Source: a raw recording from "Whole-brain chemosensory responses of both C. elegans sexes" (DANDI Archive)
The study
Adult C. elegans hermaphrodites and males are held in the U-shaped trap of a microfluidic chip, with head and tail in one field. Food, pheromone, odour, salt, osmotic and toxic cues flow past the nose in random order, each for 15 s followed by 45 s of buffer, to compare chemosensory responses across the brain between the sexes.

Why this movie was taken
It is one recording of many in that collection, not chosen for what it shows. An adult hermaphrodite (NeuroPAL strain with GCaMP6s in all neuronal nuclei) receives 10 mM copper sulfate, a toxic cue, from 15.4 to 30.5 s, its first presentation in the recording; buffer flows before and after. Left panel: head on the right (nose up), tail on the left, mid-body out of view; green is GCaMP6s (brighter with more calcium), magenta a calcium-insensitive red nuclear marker. Small specks along the body can be gut autofluorescence. Right panel: the same head enlarged 2x, GCaMP6s alone in gray. 160 frames, 0 to 59.77 s; 0.4 µm pixels (left panel). Maximum projection of 23 planes, so nuclei at different depths can overlap; fixed contrast, no motion or bleaching correction.

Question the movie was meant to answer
Does the GCaMP6s signal in head or tail nuclei change around copper delivery or removal, and if so, where and when?

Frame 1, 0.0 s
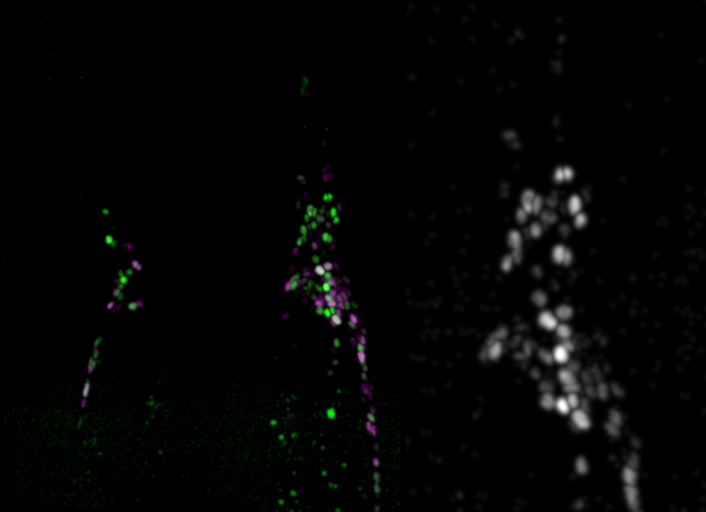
The nervous system of this adult hermaphrodite is bathed in buffer, about 15 s before copper arrives. Its amphid sensory neurons have cell bodies in the head ganglia and send dendrites to the nose, where their cilia meet the passing fluid. In other work, copper activates nociceptors, chiefly ASH with help from ADL and others, which drive interneurons such as AVA to trigger reversal. Tail phasmid neurons PHA and PHB also sense repellents, but here the cue is directed at the nose, so a tail response could travel through interneurons whose axons span the body.

GCaMP6s sits in the nuclei, so it reports calcium that spreads in from the cytoplasm, somewhat delayed and smoothed. Anterior pharyngeal and ganglion nuclei lie ahead of the dense cluster around and behind the nerve ring, from which a file of ventral cord neurons runs backward. The tail ganglia form a smaller group. Scattered spots behind the head are probably gut granules.

Several head and tail nuclei are already bright while neighbours show mainly the red marker. This may reflect ongoing activity, but resting brightness also depends on reporter expression, so only changes from this baseline can reveal a response.

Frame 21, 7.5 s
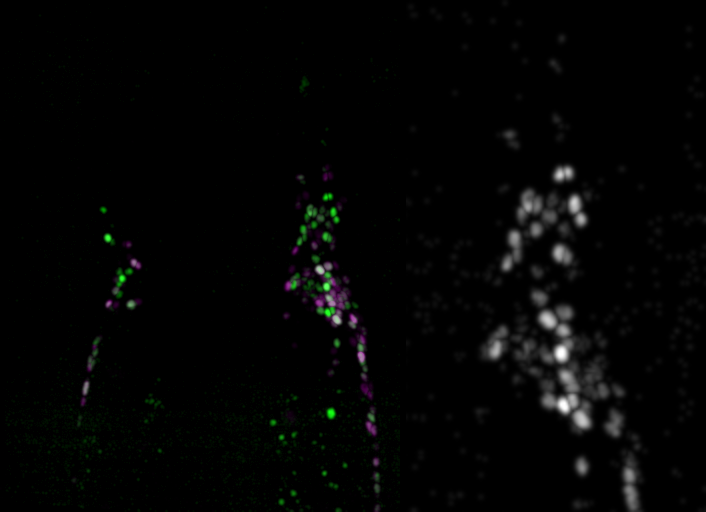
The nervous system holds one state in buffer for most of this interval and begins to leave it at the very end. The brightest nuclei around and behind the nerve ring, the anterior pharyngeal and ganglion nuclei and the tail ganglia all keep nearly the same GCaMP6s level. From about 6-7 s, however, a bright nucleus at the front of the dense cluster and its dimmer ventral neighbour start to lose calcium, already about 15% below their earlier level, while a faint nucleus at the rear of the cluster starts to gain.

The steadiness of most nuclei suggests that they owe much of their brightness to strong reporter expression or sustained calcium. The small opposed changes are more like the first step of a network switch: in other work, worms alternate between reversal neurons such as AVA, AIB and RIM and forward-run neurons such as RIB and AVB (PMC8570696). Copper is still about 8 s away, so this change is not driven by the cue. The tail slides by under 1 µm while its nuclei keep their arrangement.

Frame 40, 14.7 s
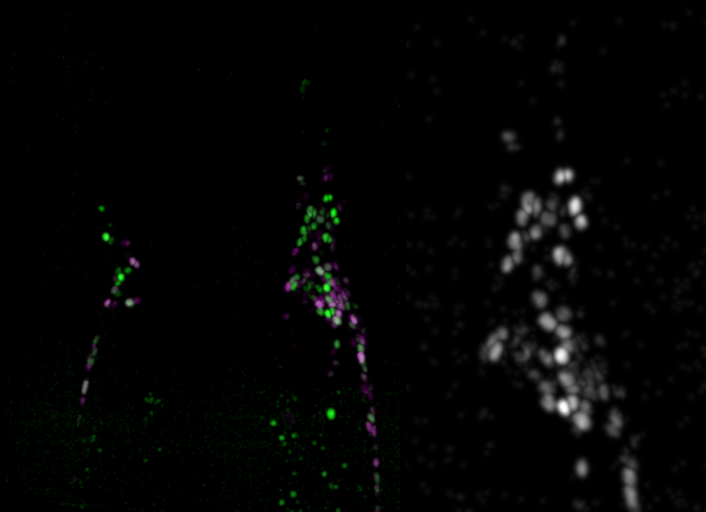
Before copper arrives, the head network switches state on its own. At least four nuclei lose calcium together from about 6.5-7.5 s: a bright one at the front of the dense cluster, its ventral neighbour, one at the rear and one between them. By 14.7 s their GCaMP6s has fallen by roughly 20 to 45%. Two faint nuclei in the rear cluster do the opposite, more than doubling between about 7 and 13 s. Such opposed groups resemble the reversal and forward sets described in other work (PMC8570696), but these cells are not identified.

The bright anterior nuclei hold steady, so bleaching or loss of focus is unlikely. The marker signal, meant to be calcium-insensitive, follows GCaMP6s in the changing nuclei, by as large a fraction or larger, so it probably contains calcium-dependent light and cannot serve here as a steady reference.

In the tail, one nucleus at the front of the ganglia, on the side away from the ventral cord, brightens modestly, by about 15%, over the same seconds, so the switch may reach the tail. Copper is due at 15.4 s and will meet a brain already in transition.

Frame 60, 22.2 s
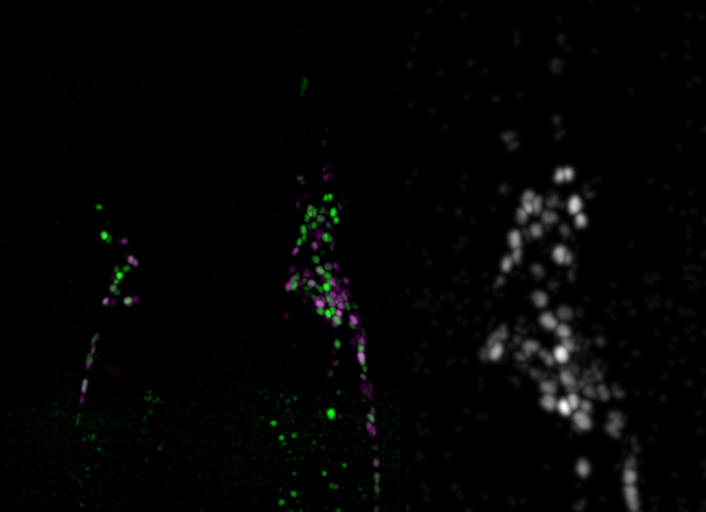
Copper arrives at 15.4 s and a few head cells gain calcium soon after. The clearest is a nucleus of the lateral head ganglia, between the outer lateral group and the brightest cluster nucleus: its GCaMP6s starts up at about 17.5-18 s, climbs steeply from 19 s and peaks near 21 s at two and a half to three times its baseline. Earlier still, from about 16 s, a large body among the anterior ganglia brightens, peaking at 18 s. It shows mainly in the marker channel, which has been following calcium, and only weakly in GCaMP6s; it may be a neuron or part of the pharynx.

The lateral position and sustained rise would suit an amphid nociceptor such as ASH, though an interneuron or spontaneous activity is possible on one presentation. A nucleus behind the outer anterior file also brightens, but it had done so before copper, so it is a poor candidate. The four cluster nuclei keep drifting down, unaffected by delivery.

A dim nucleus in the posterior tail ganglia starts a slow rise from about 16-18 s. In other work, copper applied to PHA and PHB lowers their calcium (PMC5307315), so a direct phasmid response is unlikely.

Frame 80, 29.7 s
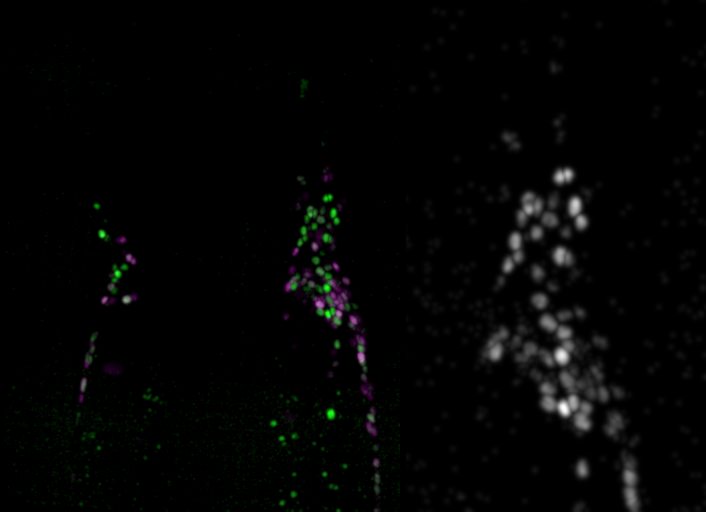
The brain's response to copper stays sparse and fades while the cue continues. The lateral ganglion nucleus starts to lose calcium from about 24-26 s and by 29.7 s has given back about half of its rise; the large anterior body declines too. If these are sensory responses, the cells are adapting to sustained copper. A spontaneous bout ending by chance remains possible, so this does not settle whether the lateral cell is ASH.

Meanwhile, a very faint nucleus beside the front of the dense cluster, on its ventral-cord side, rises steadily from about 22 s to 29 s, and another farther back on that side strengthens by about 25 s. They gain calcium as the four cluster nuclei approach their lowest level, so they may belong to the opposing network state and need not be driven by copper.

The bright anterior nuclei hold steady. In the tail, the dim posterior nucleus continues its slow rise, visible in GCaMP6s as well as in the marker channel. A signal reaching the tail during the cue is therefore possible, though one gradual ramp cannot be tied to copper.

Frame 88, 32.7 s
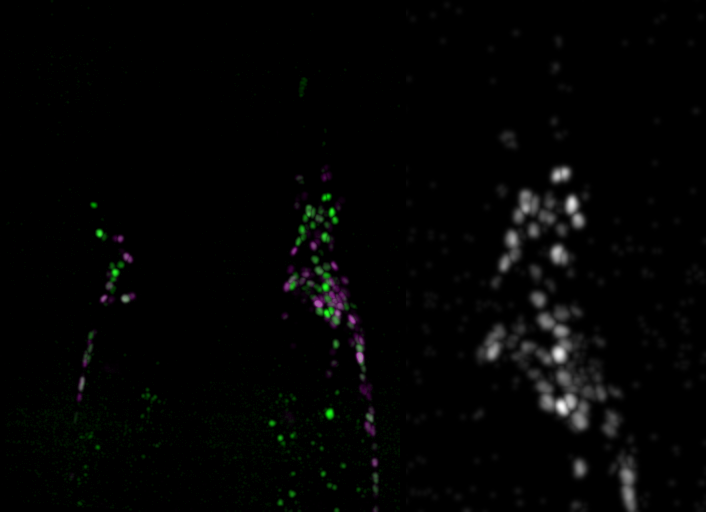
Copper delivery ends at 30.5 s without a broad burst of activity. The large anterior body, which rose first during the cue, loses most of its remaining excess between about 29 and 32 s, partly before the switch; its fit with the cue makes it the closest match to copper so far. The lateral ganglion nucleus declines at its earlier pace, so removal did not trigger its fall. A nucleus between the anterior ganglia and the dense cluster, after a high near 30-31 s, begins to weaken.

The faint nucleus beside the front of the dense cluster, on its ventral-cord side, stays up, so it does not follow removal. At about 32.3 s one of the two rear nuclei that gained calcium before copper starts to lose it, perhaps the first sign of another state change.

Body muscle may be acting as well: between 32.3 and 32.7 s the head shifts by about half a micrometre and the tail jumps at the same moment, faster than its steady slide. The dim posterior tail nucleus is at its highest GCaMP6s level, and the four cluster nuclei stay low.

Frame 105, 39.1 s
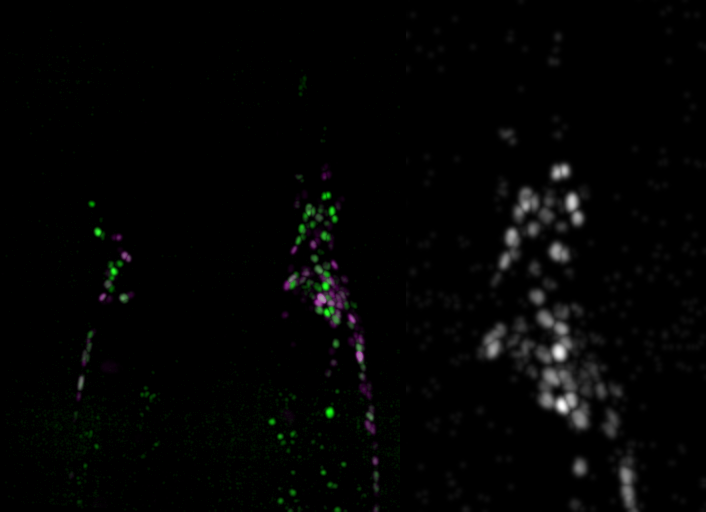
After the return to buffer, one neuron in the rear of the dense head cluster gains calcium abruptly. Its nucleus, just ahead of the brightest rear nuclei, is near background until 33 s, leaves it at about 33.3 s, is half up by 35 s and reaches a plateau near 37 s, roughly ten times brighter in GCaMP6s. This is the largest relative change seen so far, and the marker channel jumps with it.

The rise starts about 3 s after the 30.5 s switch and within a second of the small head and tail jerk. A removal response, perhaps delayed by fluid clearance, would fit; so would a motor or command neuron recruited with that movement.

Its neighbours do not hold steady. The two rear nuclei that had gained calcium before copper now lose it, falling by about 40 and 60% by 39.1 s, so the opposing state appears to be ending. The lateral nucleus that rose during copper returns to its baseline. In the tail, the dim posterior nucleus falls to about half its peak GCaMP6s and the nucleus at the front of the ganglia starts to dim. The bright anterior ganglion nuclei stay near their previous levels.

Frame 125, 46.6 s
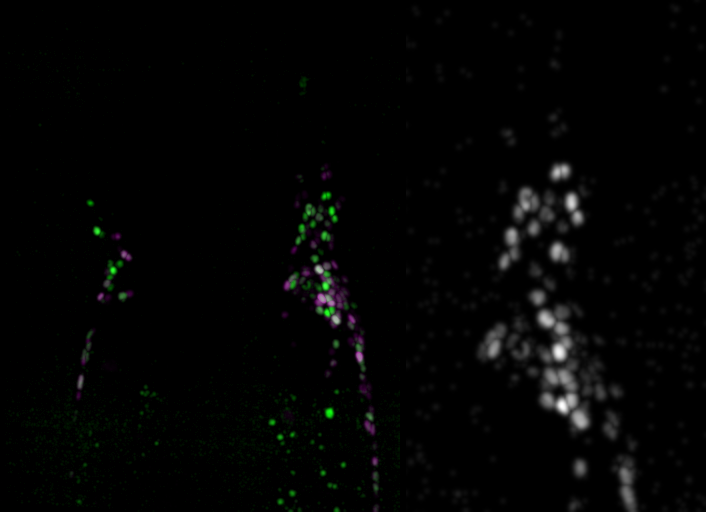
The head network switches back. The four nuclei that dimmed together before copper, at the front, middle and rear of the dense cluster, stay low until about 41-42 s and then regain calcium together; by 46.6 s the front and rear ones are about 50% brighter. Over the same seconds the opposing nuclei lose calcium: the two in the rear cluster fall to roughly half of their 39 s level or less, and the faint one beside the front of the cluster, on its ventral-cord side, fades from about 42 s. A shared rise mirrored by a shared fall points to common network drive. In other work, reversal and forward neurons alternate in this way (PMC8570696), but these cells are not identified.

The rise starts some 11-12 s after copper ended, so a spontaneous state change is more likely than a direct removal response. The neuron that surged at 33-37 s stays high and does not take part in this reversal.

The bright anterior nuclei hold steady. The tail nucleus at the front of the ganglia keeps dimming with the opposing head group, so the state change seems to include the tail.

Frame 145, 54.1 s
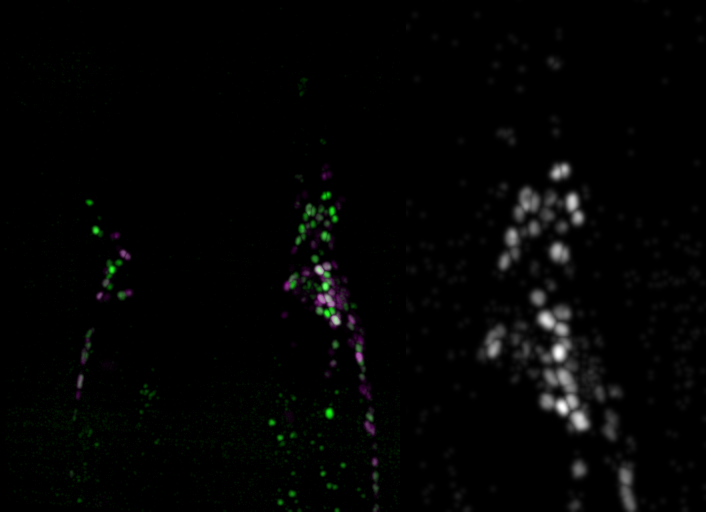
The four cluster neurons complete their shared return to an active state. The front and rear nuclei brighten by a further quarter to a third until about 52 s, then stay high through 54.1 s, and the two weaker members follow. A joint rise followed by a plateau suits a sustained network state, possibly a command state, better than a brief sensory burst. It began long after copper removal, so it is probably spontaneous, although a slow after-effect of copper cannot be excluded.

The opposing nuclei sink to their lowest levels, and the one between the anterior ganglion group and the dense cluster is barely visible. The lateral nucleus that had responded during copper stays flat at its resting level, so it follows neither group. The rear neuron that surged after removal declines slowly from its plateau but remains far above where it started.

The bright anterior nuclei hold steady, arguing against a general loss of signal. In the tail, the nucleus at the front of the ganglia is now about a third below its GCaMP6s level during the cue, in step with the opposing head group.

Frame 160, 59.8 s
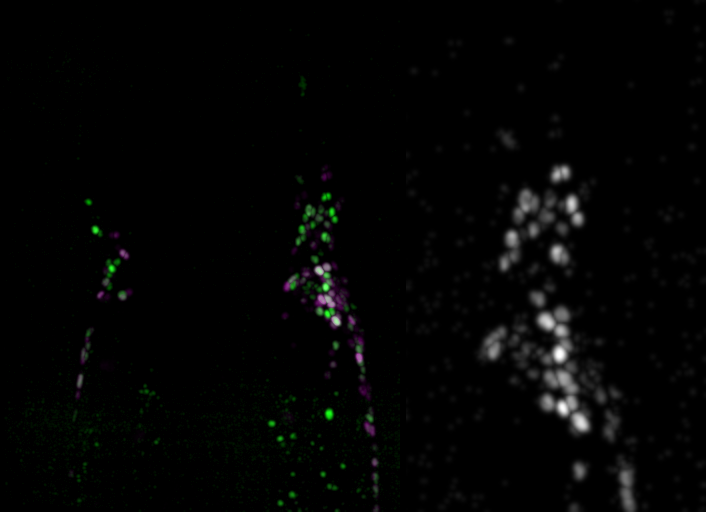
The nervous system settles into a steady state for the last 6 s. The four cluster neurons keep the calcium they regained from about 42 s, back near their starting levels, and the opposing rear nuclei stay low. That persistence favours a sustained network state over a brief sensory burst. The lateral ganglion nucleus shows no renewed rise, the rear neuron that surged after removal is still several times above its baseline, and the bright anterior nuclei hold their levels.

Across the recording, the best candidates for a copper response are the large anterior body, which rose within a second of delivery and fell around removal but is weak in GCaMP6s, and the lateral nucleus, which rose from about 2 s after delivery, peaked near 21 s and adapted; the latter is possibly a nociceptor such as ASH. The best removal candidate is the abrupt rear-cluster rise at 33 s. In the tail, one dim nucleus climbed during copper and fell afterwards, and another followed the opposing head group. One presentation, delivered while the network was already switching, cannot separate weak responses from spontaneous activity. Repeated presentations and cell identification would be needed.

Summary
Amphid neurons sample fluid at the nose and feed nerve-ring interneurons that choose between behavioural states. Nuclear GCaMP6s reports their calcium with some delay. The brain switched state before copper: from about 7 s four nuclei at the front, middle and rear of the dense cluster lost calcium together, while two rear nuclei more than doubled. After copper arrived (15.4 s), a large body among the anterior ganglia brightened from about 16 s, weakly in GCaMP6s, and a lateral ganglion nucleus rose from about 17.5-18 s, peaked near 21 s and declined from 24-26 s. After the return to buffer (30.5 s), head and tail jerked slightly at 32.5 s, a rear-cluster nucleus brightened about tenfold from 33.3 s, and the opposing rear nuclei lost calcium. From about 42 s the four cluster nuclei rose together and stayed high to the end. The bright anterior nuclei remained steady, arguing against general bleaching or focus loss. Two tail nuclei changed, one during copper and one with the head state. Responses to the cue were sparse and sat on top of a spontaneous-looking network cycle.

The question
Partly. Head signals did change around copper. Delivery candidates are the anterior body (onset about 0.7 s after the scheduled switch) and the lateral nucleus (onset 2-2.5 s after it), which may be a nociceptor such as ASH but is not identified. The best removal candidate is the rear-cluster nucleus that surged at 33.3 s, the largest relative change in the movie. The four cluster nuclei, falling from about 7 s and rising from about 42 s, fit the cue times poorly. In the tail, a dim posterior nucleus climbed during copper and fell after it; in other work copper applied to PHA and PHB lowers their calcium (PMC5307315), so a direct phasmid response is unlikely. No matching tail rise was found in two other hermaphrodites and a male given copper, and in one of those hermaphrodites strong head rises began about 2 s before the scheduled delivery. One presentation, overlapping nuclei and a drifting network state prevent assigning these changes to copper.

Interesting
1. Two opposed groups spanned the whole copper pulse: the four cluster nuclei were low while the rear pair was high, and a tail nucleus moved with the rear pair. I am confident of the pattern. They may be reversal and forward sets (PMC8570696); if so, copper did not trigger the state in which the four are active. NeuroPAL identification and buffer-only controls would test this.

2. The channel described as a calcium-insensitive marker was not insensitive. It followed the changing nuclei, often by a larger fraction than GCaMP6s, while other nuclei stayed constant, and it did so in the other animals checked. Strong GCaMP6s light in that channel, or exchanged channel labels, could explain it. Imaging each fluorophore alone would decide, and ratios to this marker should not be trusted until then.

3. The rear neuron surged within a second of the jerk. The tail also slid steadily by about 6 µm overall while the head moved by about half a micrometre. The surge may belong to a motor event, with removal of copper as its trigger or only a coincidence. Repeated pulses, muscle calcium imaging and flow-only controls would separate these.

